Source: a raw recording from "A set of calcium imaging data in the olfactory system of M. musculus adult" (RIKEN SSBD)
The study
The authors use in vivo two-photon GCaMP imaging in adult mice to record olfactory sensory neurons, their axon terminals in bulb glomeruli, and mitral/tufted cells, comparing activity during nasal airflow (natural breathing, artificial sniffing or continuous flow) and during odors at several dilutions.

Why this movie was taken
It is one trial of many, with octylamine 1:100 and periodic airflow, one artificial sniff per 0.6 s; the series also has continuous-airflow trials. Odor, dilution and airflow are inferred from file labels (airflow also from the signals). The tissue is olfactory bulb, mitral/tufted cells (dendrites in glomeruli, inferred); GCaMP variant not recorded. Both panels show the same 509 x 24 µm strip. Top: fluorescence in gray, lightly smoothed. Bottom: dF/F against the mean of 47-52 s, 4 µm blur, offset not subtracted; black no change, red +30%, yellow +80%, white +150% or more, blue -25%, cyan -50%. 207 frames, 0.106 s apart, each the mean of 3 scans, cover 47.0-68.8 s of a 76 s recording. Stimulus times are not recorded; odor onset near 54 s is inferred from signals in sampled trials. No motion or bleaching correction.

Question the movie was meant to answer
Does fluorescence along the strip change with the sniff cycle or with the odor, and if so where, when and in which direction?

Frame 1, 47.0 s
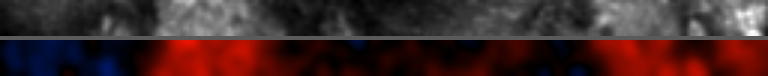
The strip probably crosses several glomeruli of the olfactory bulb, where sensory axons that usually share one receptor type excite the apical dendritic tufts of mitral and tufted cells. GCaMP fluorescence reports calcium in those tufts, entering through synaptic receptors and with spikes, and it lags and smooths the electrical activity. Local inhibitory interneurons shape this output and can push it below its resting level. Airflow alone can drive the system, because sensory neurons are known to respond to mechanical force as well as to odorants [PMC8007577]. Each artificial sniff, every 0.6 s, may therefore pace the tufts before octylamine arrives, and the trial asks whether odor adds to, replaces or suppresses that rhythm.

Odor onset is inferred at about 54 s, so this is probably the airflow-only state. Two bright territories, roughly 75 and 50-55 µm wide and so within the size range of single mouse glomeruli (median about 78 µm [PMC12686850]), sit about 20% above their own 47-52 s mean. Bright neuropil at the strip's end beyond the second is about 15% up, while the tissue between them is near its mean and the opposite end slightly below. The tufts in those territories are thus more active than their average, plausibly caught near a sniff-driven peak. One frame cannot separate that from spontaneous activity, slow drift or tissue movement; repetition at 0.6 s would.

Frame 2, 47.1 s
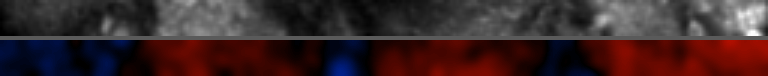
The tufts of the first territory are losing calcium while the tissue between the two territories gains a little, so the strip is not rising and falling as one. The first territory's GCaMP signal drops from about 20% above its mean to roughly 10%, and the second dims less. A stretch about 100 µm wide between them climbs from near its mean to about 10% above, which suggests it holds responsive dendrites of its own rather than just silent neuropil. The strip's far end stays raised and the opposite end slightly low.

In other recordings, mitral and tufted cells differ widely in the latency of their inhalation-linked response, because of differences in receptor input and local inhibition [PMC6597857], and staggered timing could explain this pattern. The first territory's fall of about 10 percentage points in 0.1 s is within reach of GCaMP decay. A small tissue shift may still contribute, especially at the small patch that dips below its mean beside the middle stretch. Return of the same sequence after 0.6 s would favour sniff pacing.

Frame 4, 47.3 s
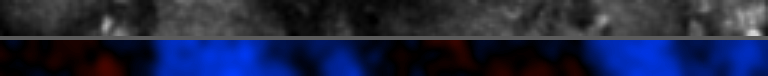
The tufts of both bright territories are swinging into the low phase of their cycle, the first ahead of the second. The first territory passes below its mean by 47.2 s, while the second is still close to its mean. By 47.3 s both sit roughly 20-25% below, and the neuropil at the strip's end has followed less deeply. The middle stretch holds its raised calcium longest and only then falls to near zero, while the opposite end drifts slightly above its mean.

A swing from peak to trough in about 0.3 s is half of a 0.6 s sniff, which fits airflow-paced drive, though one swing does not show a rhythm. Receptor input probably wanes between sniffs and local inhibition may hasten the fall. Being below a mean that includes the peaks does not itself show inhibition. Bright structures keep their positions, so the sideways shift I raised earlier looks less likely; movement in depth remains possible.

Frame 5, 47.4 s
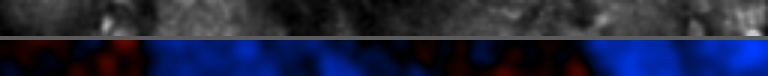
The tufts of the first territory have begun to regain calcium while those of the second are still close to their low point, so the first leads on the way up as it did on the way down. Its GCaMP signal recovers from about 20% below its mean to roughly 10-15% below, whereas the second has barely moved, from just under 20% below to about 17%. The neuropil at the strip's end keeps falling to about 20% below, so its shallower dip at 47.3 s reflected a later phase rather than a weaker response. The middle stretch stays near its mean, and the opposite end very slightly above.

The first territory's upturn probably marks receptor input from the next sniff reaching its mitral and tufted cells, with the others delayed by slower input or longer local inhibition. This staggered order is harder to explain by a single movement of the whole tissue in depth. The rise so far spans only one frame, so a return to peak near 47.6 s remains the test of sniff pacing.

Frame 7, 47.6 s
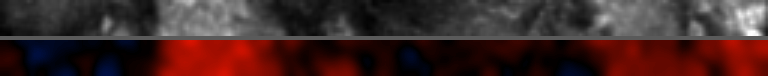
The tufts have completed one full cycle, back to the 47.0 s pattern after 0.6 s, as expected if each artificial sniff paces them. The first territory leads, jumping from about 10-15% below its mean to 20% above within one frame, then holding. The second climbs to about 10% above and edges higher, while the neuropil at the strip's end only reaches its mean at 47.5 s and about 20% above at 47.6 s. A small patch between the first territory and the middle stretch stays low through this rise and recovers only in the last frame. One cycle cannot show whether it follows the sniffs late or fluctuates on its own.

The steep rise suggests a synchronous volley of receptor input, with different delays probably set by receptor kinetics and local inhibition. The middle stretch stays within a few percent of its mean, so its earlier small gain has not yet repeated. The opposite end is also close to its mean. One repeat supports sniff pacing; further cycles must confirm it.

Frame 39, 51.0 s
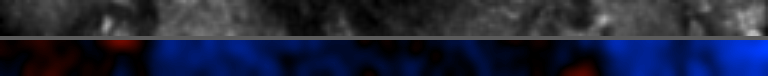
The sniff-paced rhythm is holding steady, with no sign of an odor-driven state. The tufts' low-phase pattern at 51.0 s matches that at 47.4 s, exactly six 0.6 s cycles earlier, and the latest cycle spans a similar swing, about 20% below to nearly 20% above the mean. The first territory again leads: it jumps up by 50.5 s and is falling at 50.7 s, while the second is still at its peak. The strip's end rises later, as before. Averaged over these cycles the second trails the first by only about 0.03 s and the strip's end by about 0.06 s, so the delays are short but reproducible. Receptor input thus probably arrives with fixed timing, without marked adaptation.

The middle stretch now varies only within about 5% of its mean. The opposite end and a small patch beside the second territory run weakly against the large territories, which could reflect local inhibition, late input or slight sniff-locked movement. The small patch between the first territory and the middle stretch has shown no steady 0.6 s cycle, so its early dips were probably its own irregular fluctuation.

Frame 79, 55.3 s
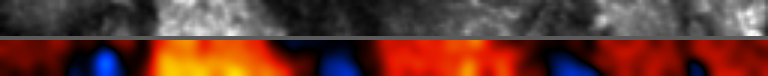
Octylamine has probably now reached the nose, adding to the sniff rhythm rather than replacing it and recruiting tufts that barely took part before. The change begins with one sniff at about 54.6 s. The first territory's GCaMP peak rises from about 20% to 85% above its mean, yet it then falls about 10% below. The second also peaks higher, near 45%, and empties between sniffs. The middle stretch becomes the strongest responder, averaging about 130% at 54.8 s and at least 150% in its core. It then decays to about 35% by 55.3 s with no new rise, even as the next sniff lifts the first territory again.

The opposite end joins last: it peaks near 60% at 54.9-55.0 s, about 0.2 s after the first. Its faint signal before odor ran half a cycle behind the first, later than this, so late excitation alone may not explain that counter-phase. Such delays could reflect receptor affinity and local inhibition.

Small structures beside the opposite end and the patch before the middle stretch fall roughly 10-30% below their means. The patch beside the second territory turns low only after the first odor peak. This is consistent with odor-evoked lateral inhibition, although local tissue movement could contribute. Structures otherwise hold position, and such large, staggered rises argue against motion as the main cause.

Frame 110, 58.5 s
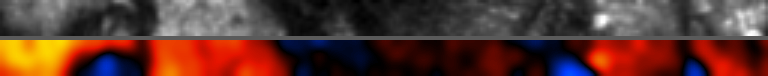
The odor response has become selective: the middle stretch answered only the first odor sniff, while tufts elsewhere still follow each one. After its onset burst decayed, the middle stretch makes no comparable rise and now stays within about 10-15% of its pre-odor mean. The first territory's peaks reach about 100% near 56.5 s and ease to 85-90% by 58.5 s, falling to about its mean between sniffs. The second reaches about 45%, and the opposite end about 60-65%, peaking roughly 0.2 s after the first.

Because the others persist with only slight decline, loss of odor or a failing indicator is unlikely. Sensory neurons of the middle stretch's receptor type may have adapted, or inhibition of their terminals or tufts may have built up. Failure by the very next sniff, 0.6 s later, requires either process to act fast; calcium alone cannot separate them.

Bordering patches remain roughly 10-25% below their means, consistent with sustained inhibition. A cell-body-sized structure on the near edge of the second territory pulses with the sniffs and stays at or above its mean at the trough, so it is probably a separate odor-excited cell, though a shift in focus is possible.

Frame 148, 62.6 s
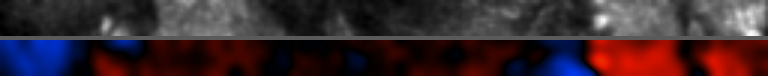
Octylamine's drive switches off at about 60.5 s, although the valve time is not recorded. Ten strong pulses, one per sniff, end with the first territory's last peak near 80% at 60.1 s and the opposite end's near 60% at 60.4 s. At the next sniff neither rises, while the second territory still does, so sniffs still reach the nose. The first territory instead stays 10-18% below its mean for about 0.6 s, then returns to within 10% with only a weak rhythm. The second cycles from about 15-20% below its pre-odor mean to 20-30% above, near its pre-odor swing. The middle stretch shows only small rises, up to about 15%.

The opposite end now sits 10-17% below its mean throughout the cycle. Such after-suppression could reflect lingering inhibition or calcium-activated hyperpolarization in the tufts, while adapted sensory input could explain the first territory's weakness.

Two cell-body-sized structures between those regions cross from below to above their mean near 60 s and now pulse to about 55% as the territories reach their trough. They may be cells rebounding from odor-evoked inhibition; some juxtaglomerular cells are known to be inhibited by odor or to respond at its offset [PMC3578271]. The low patch beside the second territory and the raised cell at its edge outlast the odor response. Slow inhibition and excitation could do this, as could a local change of depth; structures have slid sideways by only about 1 µm or less, too little to account for it.

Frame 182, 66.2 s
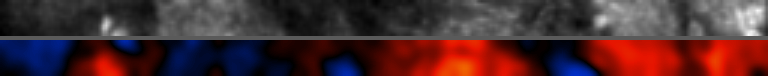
The network has not returned to its pre-odor state: glomerular territories are recovering separately, probably because their receptor input and local inhibition reset at different rates. The second territory still follows the sniffs, from about 15-20% below its pre-odor mean to 25% above. The first drifts down to about 5-10% below with hardly any rhythm, while the opposite end has partly recovered, to roughly 5-10% below.

The middle stretch, which had dropped out during odor, climbs from its mean to about 20-25% above within 0.2 s, and above 40% in its brightest parts. At the same phase one sniff earlier it stayed within about 3% of its mean, so this is a sniff-to-sniff surge, not yet a restored rhythm. Recovering receptors, waning inhibition or a dendritic burst could explain it.

The two small structures near the opposite end still pulse every sniff, to about 50-65%, in the others' trough. Growth over several seconds is slow for a brief rebound, so late-phase firing or sniff-locked movement in depth also fits. The cell at the near edge of the second territory has subsided to little more than its neighbour's swing. A different structure, beyond the second territory at the start of the strip's end, has gradually brightened to about 30%.

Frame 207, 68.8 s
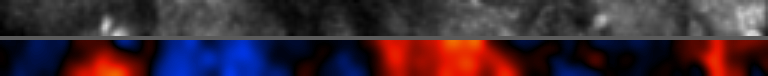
The middle stretch has regained a sniff rhythm, stronger than before odor, while the first territory has sunk further into suppression. Over the latest sniff the middle stretch falls from an average peak near 40% above its pre-odor mean, about 75% in its brightest parts, to under 10%, then climbs back to about 35%, peaking up to 0.1 s after the second territory. My 66.2 s "surge" was therefore probably an early sign of this recovery. Its receptor input may have recovered, or inhibition of its tufts waned.

The second territory nearly keeps its pre-odor swing, so sniffs still reach the nose. The first stays about 10-15% below its mean without a rhythm. General bleaching would dim its neighbours too, so lost receptor input, lasting inhibition or a local focal shift is likelier.

The opposite end rises to near its mean in the others' trough, together with the small structures beside it, which now reach about 75% at their brightest; this fits shared late-phase input or sniff-locked movement. The cell at the near edge of the second territory again cycles around its mean, like its neighbours. The structure beyond the second territory stays 20-35% raised with little rhythm, so its slow rise could be tonic calcium in a cell or a change of focus.

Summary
Sensory axons excite mitral and tufted cell tufts within glomeruli, while local interneurons limit and time their output; GCaMP reports the tufts' calcium. Before odor (47.0-54.5 s), the first and second territories and the strip's end rise and fall every 0.6 s, about 20% below to 20% above their mean, with the first leading the second by about 0.03 s and the strip's end by about 0.06 s.

From about 54.6 s octylamine has probably added drive. The first territory peaks at 85-100%, the second near 45%, the opposite end at 60-65% and 0.2 s late. The middle stretch answers the first odor sniff most strongly, averaging about 130% with a core of at least 150%, then fails from the second sniff on. Small structures beside the opposite end fall below baseline from about 54.7 s. The others give ten sniff-locked pulses.

Odor drive stops at about 60.5 s, and recovery is uneven. The second territory keeps cycling. The first loses its rhythm and drifts to 10-15% below its mean, and the opposite end is suppressed by 10-17%, then partly recovers. The middle stretch regains a stronger rhythm, averaging up to 40% at 68.1 s.

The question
Yes to both. Fluorescence follows the sniff cycle in the first and second territories and the strip's end, where a 0.6 s rhythm accounts for about 95% of the pre-odor variation. In both continuous-airflow trials of this strip, that rhythm is absent before odor, so periodic airflow paces it. From 54.6 s the signal rises in both territories, the strip's end, the middle stretch and the opposite end, while small bordering structures fall; the response then becomes selective and ends near 60.5 s, leaving region-specific increases and decreases. The other periodic trial repeats the main odor pattern. Under continuous airflow the odor instead lowers the second territory by 20-25%, so the sign of its response depends on airflow. Inferred odor timing, few trials, uncorrected motion and no blank-odor control limit attribution. Percentages from dim regions are probably underestimates because the detector offset remains. Reduced calcium does not by itself prove inhibition.

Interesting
1. The small structures beside the opposite end reverse sign. They are suppressed from about 54.7 s, cross baseline near 60 s, then pulse every 0.6 s in the territories' trough with peaks growing to about 75%. All four trials show the reversal, but clear late pulses appear only with periodic airflow. Sideways movement of about 1 µm or less is too small to cause it. Odor-inhibited or offset-responsive juxtaglomerular cells, lasting disinhibition or a change of depth remain possible. Confidence: high in the pattern, low in the cause. Test with a calcium-insensitive second fluorophore and volumetric imaging.

2. The middle stretch responds most strongly, drops out within one sniff, then returns with a stronger rhythm than before. In continuous-airflow trials it fires irregular bursts during and after odor, so its late activity does not require sniffs and its excitability may simply be raised. Fast receptor adaptation or presynaptic inhibition could silence it. Confidence: moderate. Image axon terminals and tufts together, varying concentration and blocking GABA-B receptors.

3. The first territory loses its rhythm after odor while the second keeps its own, in both periodic trials. This suggests glomerulus-specific adaptation or inhibition, since sniffs still arrive. Its slow fall to 10-15% below baseline is not matched in the other trials, so that part may be drift. Confidence: moderate for the lost rhythm, low for the fall. Repeat with longer recovery, blank-odor controls and glutamate imaging of sensory input.

